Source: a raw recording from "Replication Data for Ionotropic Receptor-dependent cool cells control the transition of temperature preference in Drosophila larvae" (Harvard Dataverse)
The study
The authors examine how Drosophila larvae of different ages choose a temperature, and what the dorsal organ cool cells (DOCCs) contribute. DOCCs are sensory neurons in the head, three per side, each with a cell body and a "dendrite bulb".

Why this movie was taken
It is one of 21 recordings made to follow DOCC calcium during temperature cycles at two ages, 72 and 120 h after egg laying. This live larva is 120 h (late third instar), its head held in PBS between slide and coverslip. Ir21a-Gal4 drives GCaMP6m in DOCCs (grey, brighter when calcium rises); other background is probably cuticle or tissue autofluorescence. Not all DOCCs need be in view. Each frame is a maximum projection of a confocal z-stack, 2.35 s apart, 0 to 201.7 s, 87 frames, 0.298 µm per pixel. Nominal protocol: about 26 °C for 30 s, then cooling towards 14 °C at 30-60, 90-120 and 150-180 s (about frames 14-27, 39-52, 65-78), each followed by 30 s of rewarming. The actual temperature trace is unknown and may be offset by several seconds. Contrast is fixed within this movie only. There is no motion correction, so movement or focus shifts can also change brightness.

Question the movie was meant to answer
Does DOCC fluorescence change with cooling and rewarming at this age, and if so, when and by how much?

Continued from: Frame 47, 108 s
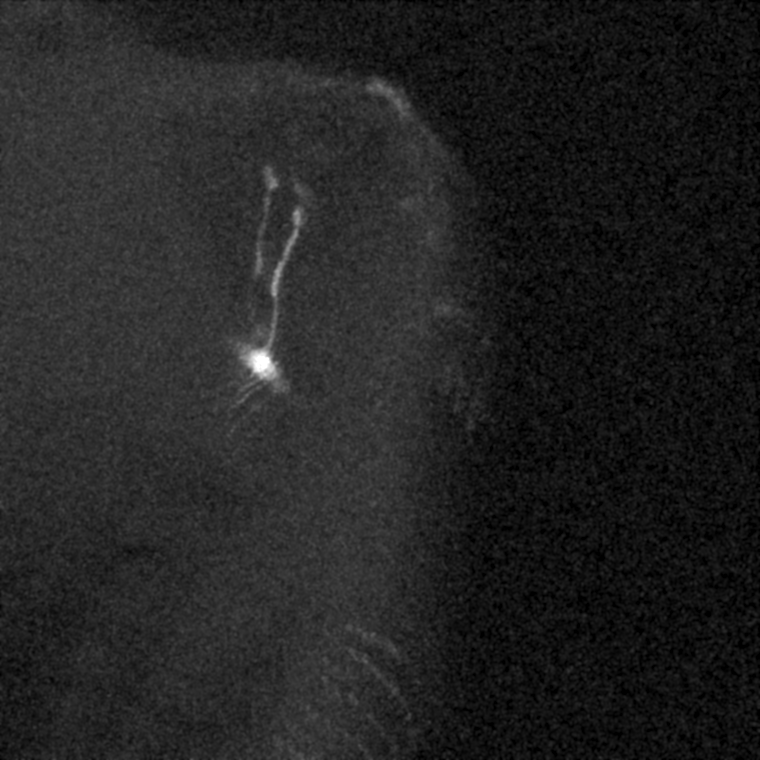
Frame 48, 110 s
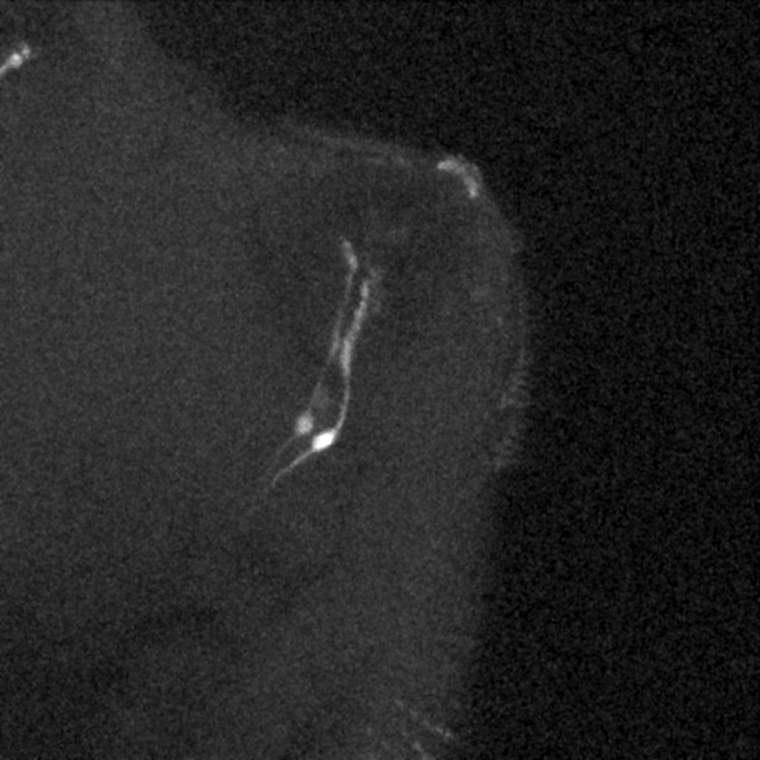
The cool cells are still strongly active about 20 s into the second nominal cooling, now in a view sharp enough to separate them again. The brighter soma is compact but near display white, its dimmer neighbour is clearly raised, and each sends its own process rearward, probably axons converging toward the brain. The halo and parallel strands at 108 s were therefore motion, and the dimmer cell's dendrite is again nearly continuous, so its gap was not lost calcium.

The larva has shifted its head by several soma widths, carrying neurons and tip together. This brings a bright process ending in small lobes into view on the far side of the head. It may be dendrites and bulbs of the opposite dorsal organ's cool cells, active in the same cooling, but without a baseline view a cuticular structure remains possible.

A faint body lies just forward of the dimmer soma, still a candidate weak or out-of-focus third cell.

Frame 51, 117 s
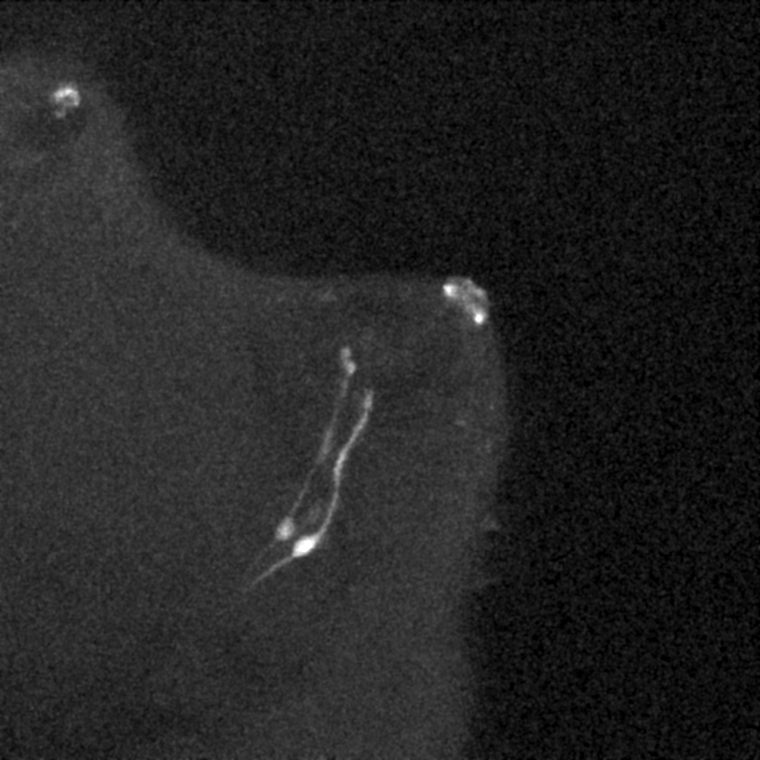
The cool cells remain strongly active about 27 s into the second nominal cooling, again with no clear adaptation: the dimmer soma, the better gauge, is about as bright as at 110 s, and the brighter one is still near display white. Calcium entry is probably still matching removal. The row of somata at 115 s is motion duplication, and it resolves to the same pair by 117 s.

The faint body just forward of the two somata is again visible at 117 s and keeps its place between the dendrites as the head moves, strengthening the case for a third cool cell that is weakly labelled, weakly responsive or out of focus.

The larva moves its head abruptly between 113 and 117 s, deepening the notch between its two head lobes. An arc on the opposite lobe now resembles the near tip patch, suggesting paired surface sensory structures. At 115 s a bright spot on that lobe's edge is separate from the lobed process seen at 110 s, so the process may still be the opposite cool cells' dendrites, now out of view.

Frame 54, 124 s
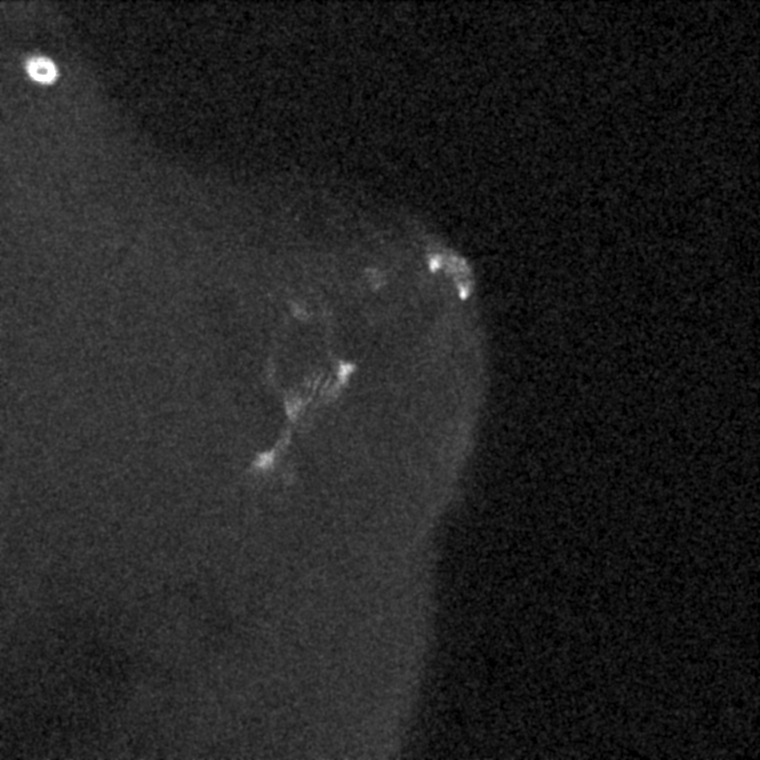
The cool cells are probably beginning to switch off as the second nominal rewarming starts, though head movement and focus confuse the view. The dimmer soma loses about two-thirds of its signal between 117 and 120 s and is almost lost by 122 s, and its proximal dendrite and both rearward processes weaken with it. Its forward dendrite and bulb persist, however, and the brighter cell keeps a clipped soma and a strong bulb. The faint third body does not fade with the dimmer soma; it is at its clearest at 120 s, so the imaged depth may be shifting toward it and away from the dimmer soma. The dimmer soma was also the first to fade in the first rewarming, at 61-68 s, so its loss probably mixes a real calcium fall with a change of focus.

By 124 s the larva has moved its head sharply, flattening the notch between the lobes. The brighter dendrite splits into fine parallel strands, so the dimmer, blurred soma is not reliable evidence of switching off.

The arc on the opposite lobe has become an intense closed ring, resembling the ring seen at 38 s more than the near tip patch, which weakens my suggestion of a matched pair.

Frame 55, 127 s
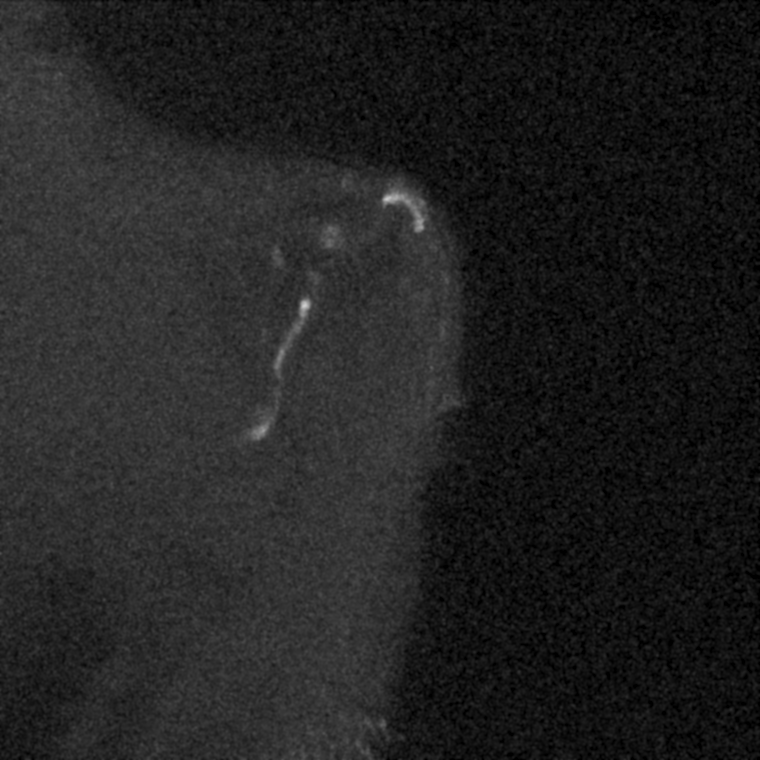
The cool cells are now probably switching off in earnest, about 7 s into the second nominal rewarming. The brighter cell can be judged again because its dendrite has resolved from parallel strands into one sharp process, yet its soma is far below the near-white level of 122 s. Warming has probably closed the cooling-activated channels, leaving pumps to clear calcium while GCaMP6m lags. The soma is blurred and may be partly out of focus, so the size of this fall is uncertain. Its compact forward tip, the probable bulb, now outshines the soma, but focus could explain that as readily as slower calcium loss in the bulb.

The dimmer cell has lost its visible soma and nearly all its dendrite, leaving at most a faint patch forward. Because the loss now reaches beyond its rear, calcium decline becomes more likely than I allowed at 120-122 s.

The larva is still turning its head: the ring has vanished and the tip patch narrows to an arc, so tilt may exaggerate both losses.

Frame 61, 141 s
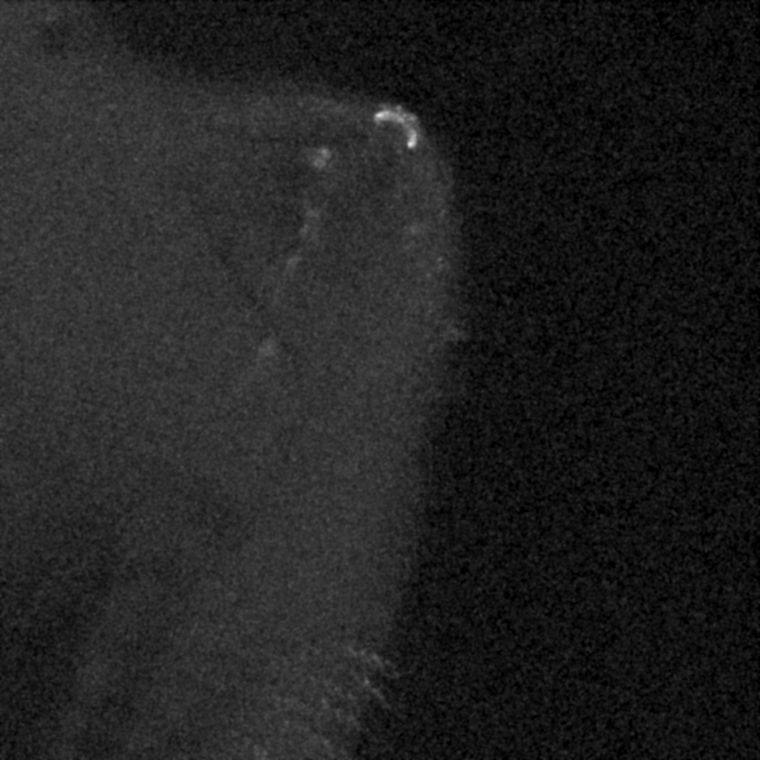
The cool cells finish switching off during the second nominal rewarming, and this time the larva holds its head fairly steady. From 127 to 131 s the brighter cell's soma loses about three-quarters of its remaining signal, its dendrite fades with it, and its compact tip, the probable bulb, stays visible longest and dims to a faint bead by about 134 s. The faint patch left from the dimmer cell disappears too. From 136 to 141 s little changes. As in the first rewarming, the brighter cell settles below its level before the first cooling, so warming has probably closed even the channels open at rest, and pumps have cleared most of the calcium. The bulb's lag could mean slower clearance there, but forward structures, including the tip arc, are again the ones best in view, so focus is the likelier cause.

The tip arc stays bright as the nearby bulb and dendrite fade, so bleaching or loss of the forward focus is unlikely to explain their decline. The weak body left at the soma position is mostly the third body, which has barely dimmed.

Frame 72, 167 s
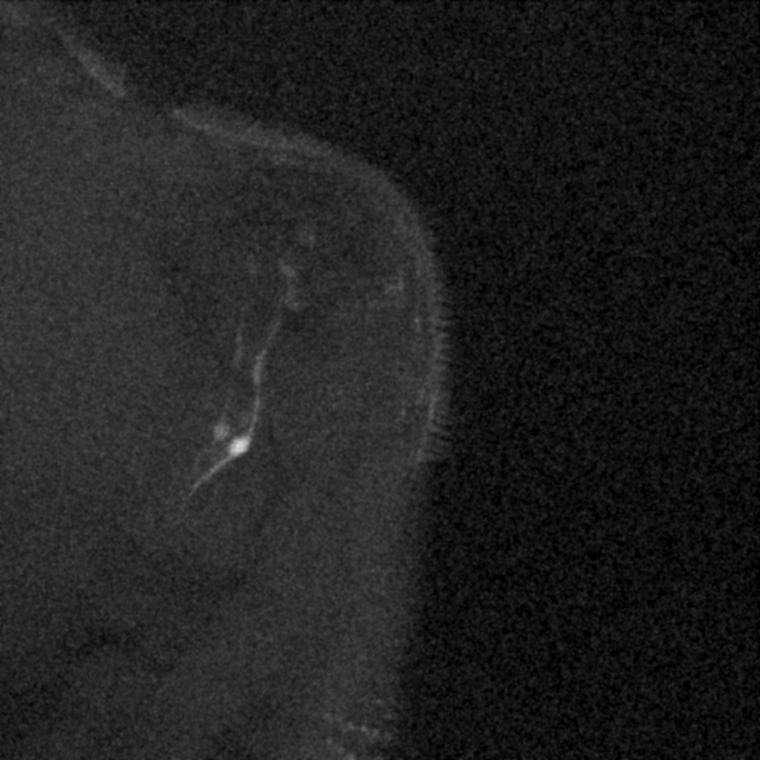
The cool cells fire again on the third nominal cooling, so the response has now followed all three ramps. They stay near their rewarmed low level through 155 s, when the somata are faint and blurred. A rearward process, probably an axon, shows by 157 s, the brighter soma brightens by 159-164 s, and by 167 s that cell is strong from axon to dendrite, with the dimmer soma and part of its dendrite raised. The process again appears before the soma, as at 94 s, but tilt or focus could still explain that order.

The brighter soma passes the same level about 13 s after nominal onset, against about 6 s on the second ramp and less than 1 s on the first. A temperature trace that lags its nominal schedule would produce this growing delay most simply; weaker responsiveness is possible, and poor focus could add to it.

The larva is turning and drawing back its head: the tip arc disappears by 155 s and the neurons shift rearward. The 162 s frame is blurred, which probably exaggerates the jump to 167 s. However, the forked swelling beyond the brighter dendrite barely changes, favouring a real calcium rise and suggesting that it is not a strongly responding bulb.

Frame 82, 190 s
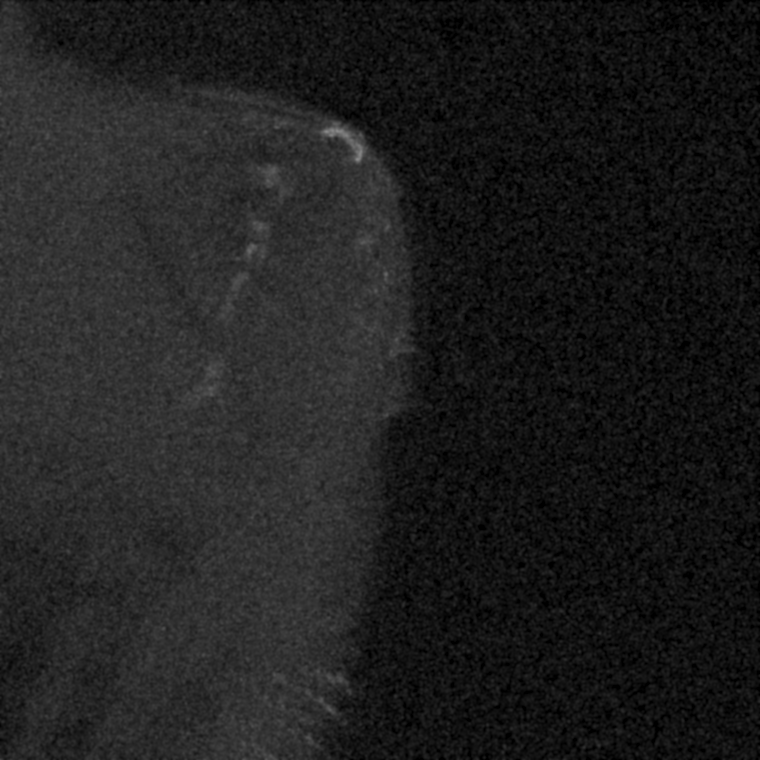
The cool cells complete their third response, then switch off around the nominal start of rewarming. Both are strongly active from 171 to 176 s, with dendrites ending in compact probable bulbs; by 178 s the dimmer soma has already halved, and by 183 s it is almost lost and the brighter soma has fallen below half. By 190 s only faint traces of the brighter cell's path remain. The brighter soma was above half its clipped peak for only about 16 s, against about 38 and 27 s on the first two ramps, a shortening that comes mostly from later starts. Warming has probably closed the cooling-activated channels, leaving pumps to clear calcium.

The brighter cell's bulb lies short of the forked swelling, further separating that weak structure from the responding dendrite. The tip arc returns between 178 and 183 s, by head tilt or a thermal focus shift, which probably exaggerates the early somatic loss. From 183 to 190 s, however, the arc and broad swelling persist while the brighter dendrite and bulb fade, favouring a real calcium fall.

The bulbs again outlast their somata, but they also became clear several seconds after them, so forward structures probably come into focus late in each cycle. The faint body at the soma position is probably the third cell, with the brighter cell nearly at its low level.

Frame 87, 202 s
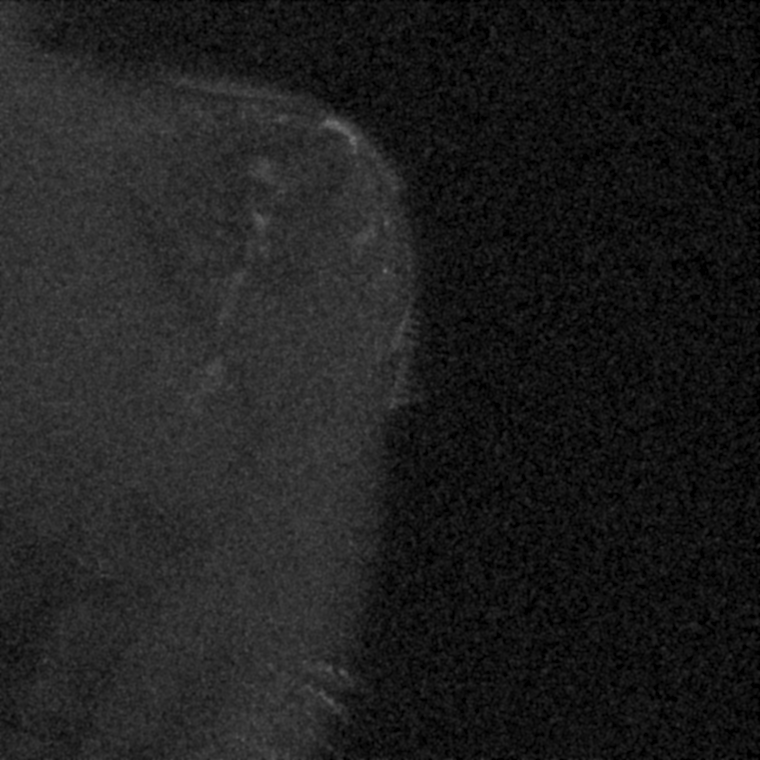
The cool cells settle to a low level during the third nominal rewarming, and no new response appears before the recording ends. The steep fall is already over: from 190 to 202 s the brighter cell's dendrite and probable bulb lose only a little more signal, and the dimmer cell stays undetectable. The faint path and weak body at the soma position persist; the body is probably mostly the third cell, with the brighter cell's added calcium cleared by pumps. The larva holds its head fairly still, but the tip arc and broad swelling also dim slightly, so a small tilt or focus drift could explain some of this last fading.

Across the movie, two cells brighten during all three nominal coolings and fall on rewarming, below their level before the first cooling, so this late third-instar larva's cool cells remain cooling-responsive and are probably suppressed by warming. The dimmer soma, never clipped, rises to about ten times its resting height above the tissue on the first ramp, and its peaks are about a fifth and a quarter lower on the second and third. The brighter soma's true peak is hidden by clipping. A third soma is visible at rest and shows no measurable response, though it is often out of focus.

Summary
Dorsal organ cool cells are head sensory neurons that report cooling. In other work, Ir21a, Ir25a and Ir93a mediate their cooling responses; calcium enters, axons carry the signal to the brain, and warming lowers calcium (PMC4851551, PMC5052030). Here three probable somata were faintly visible at rest. Two brightened slightly at 28-30 s and strongly by 33 s, from dendrite to rearward process, and stayed active to about 59 s. The dimmer one faded from 61-63 s and the brighter from 66-75 s, and both were weakest at 80-91 s. They rose again at 94-101 s, stayed active to about 117-122 s, and were low by 134-141 s. The third rise came at 157-167 s, with a fall from 178 to 190 s. Each rewarming took the brighter soma to about a third to a half of its level before the first cooling, so warming probably closes channels open even at rest, and pumps clear calcium while GCaMP6m lags. Head movements, notably at 35, 40, 108, 115 and 124 s, and probably thermal focus shifts, blurred the neurons or changed their focus.

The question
Mostly answered for this larva. Fluorescence does change at this age: two cells brighten in all three nominal coolings and fall on rewarming. Rises appear at 30-33 s (frames 14-15), 94-101 s (41-44) and 157-167 s (68-72); falls run over 61-80 s (27-35), about 120-134 s (52-58) and 178-190 s (77-82). Falls with the head fairly still, at 70-75, 127-134 and 183-190 s, best exclude movement. For size, after undoing the display gamma and subtracting nearby tissue, the dimmer soma reached about ten times its resting height on the first ramp, then peaks about 18% and 27% lower. Bleaching, focus or an incomplete third response could explain that decline. The brighter soma rose at least fourfold before clipping, so its peak is unknown. Exact latency needs the temperature trace. Two other 120 h larvae and one 72 h larva from the same dataset also responded to all three coolings, but these few recordings, with unmatched contrast, cannot show an age effect.

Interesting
1. The starts drifted later, to about 0, 6 and 13 s after nominal cooling onset, and the brighter soma stayed above half its clipped peak for about 38, 27 and 16 s. The companion recordings also start late on the third cycle and shorten, so a temperature trace that lags its schedule is the likeliest cause (moderate confidence), with adaptation possible. Recording temperature beside the head would test it.

2. The cells differ. A third soma, the most anterior, stayed near its resting brightness whenever it could be seen. Its position fits the slower B-type cool cell (PMC11459462), but it was out of view for much of the first cooling, so weak response and poor focus are not separated. A calcium-independent red label, with ratios for each cell, would test this.

3. Axons appeared first on the second and third rises, and bulbs both appeared later than their somata and outlasted them on rewarming. The tip arc, probably autofluorescent cuticle, also returned in each rewarming, so a focus shift moving toward the front of the head explains this better than slow calcium clearance in bulbs. Imaging a deeper stack in an immobilised head would test it.

4. The dimmer soma showed no clear decline within the first two ramps, consistent with cells signalling ongoing cooling (moderate confidence). Holding temperature after a cooling step would separate rate sensing from absolute-temperature sensing and adaptation.

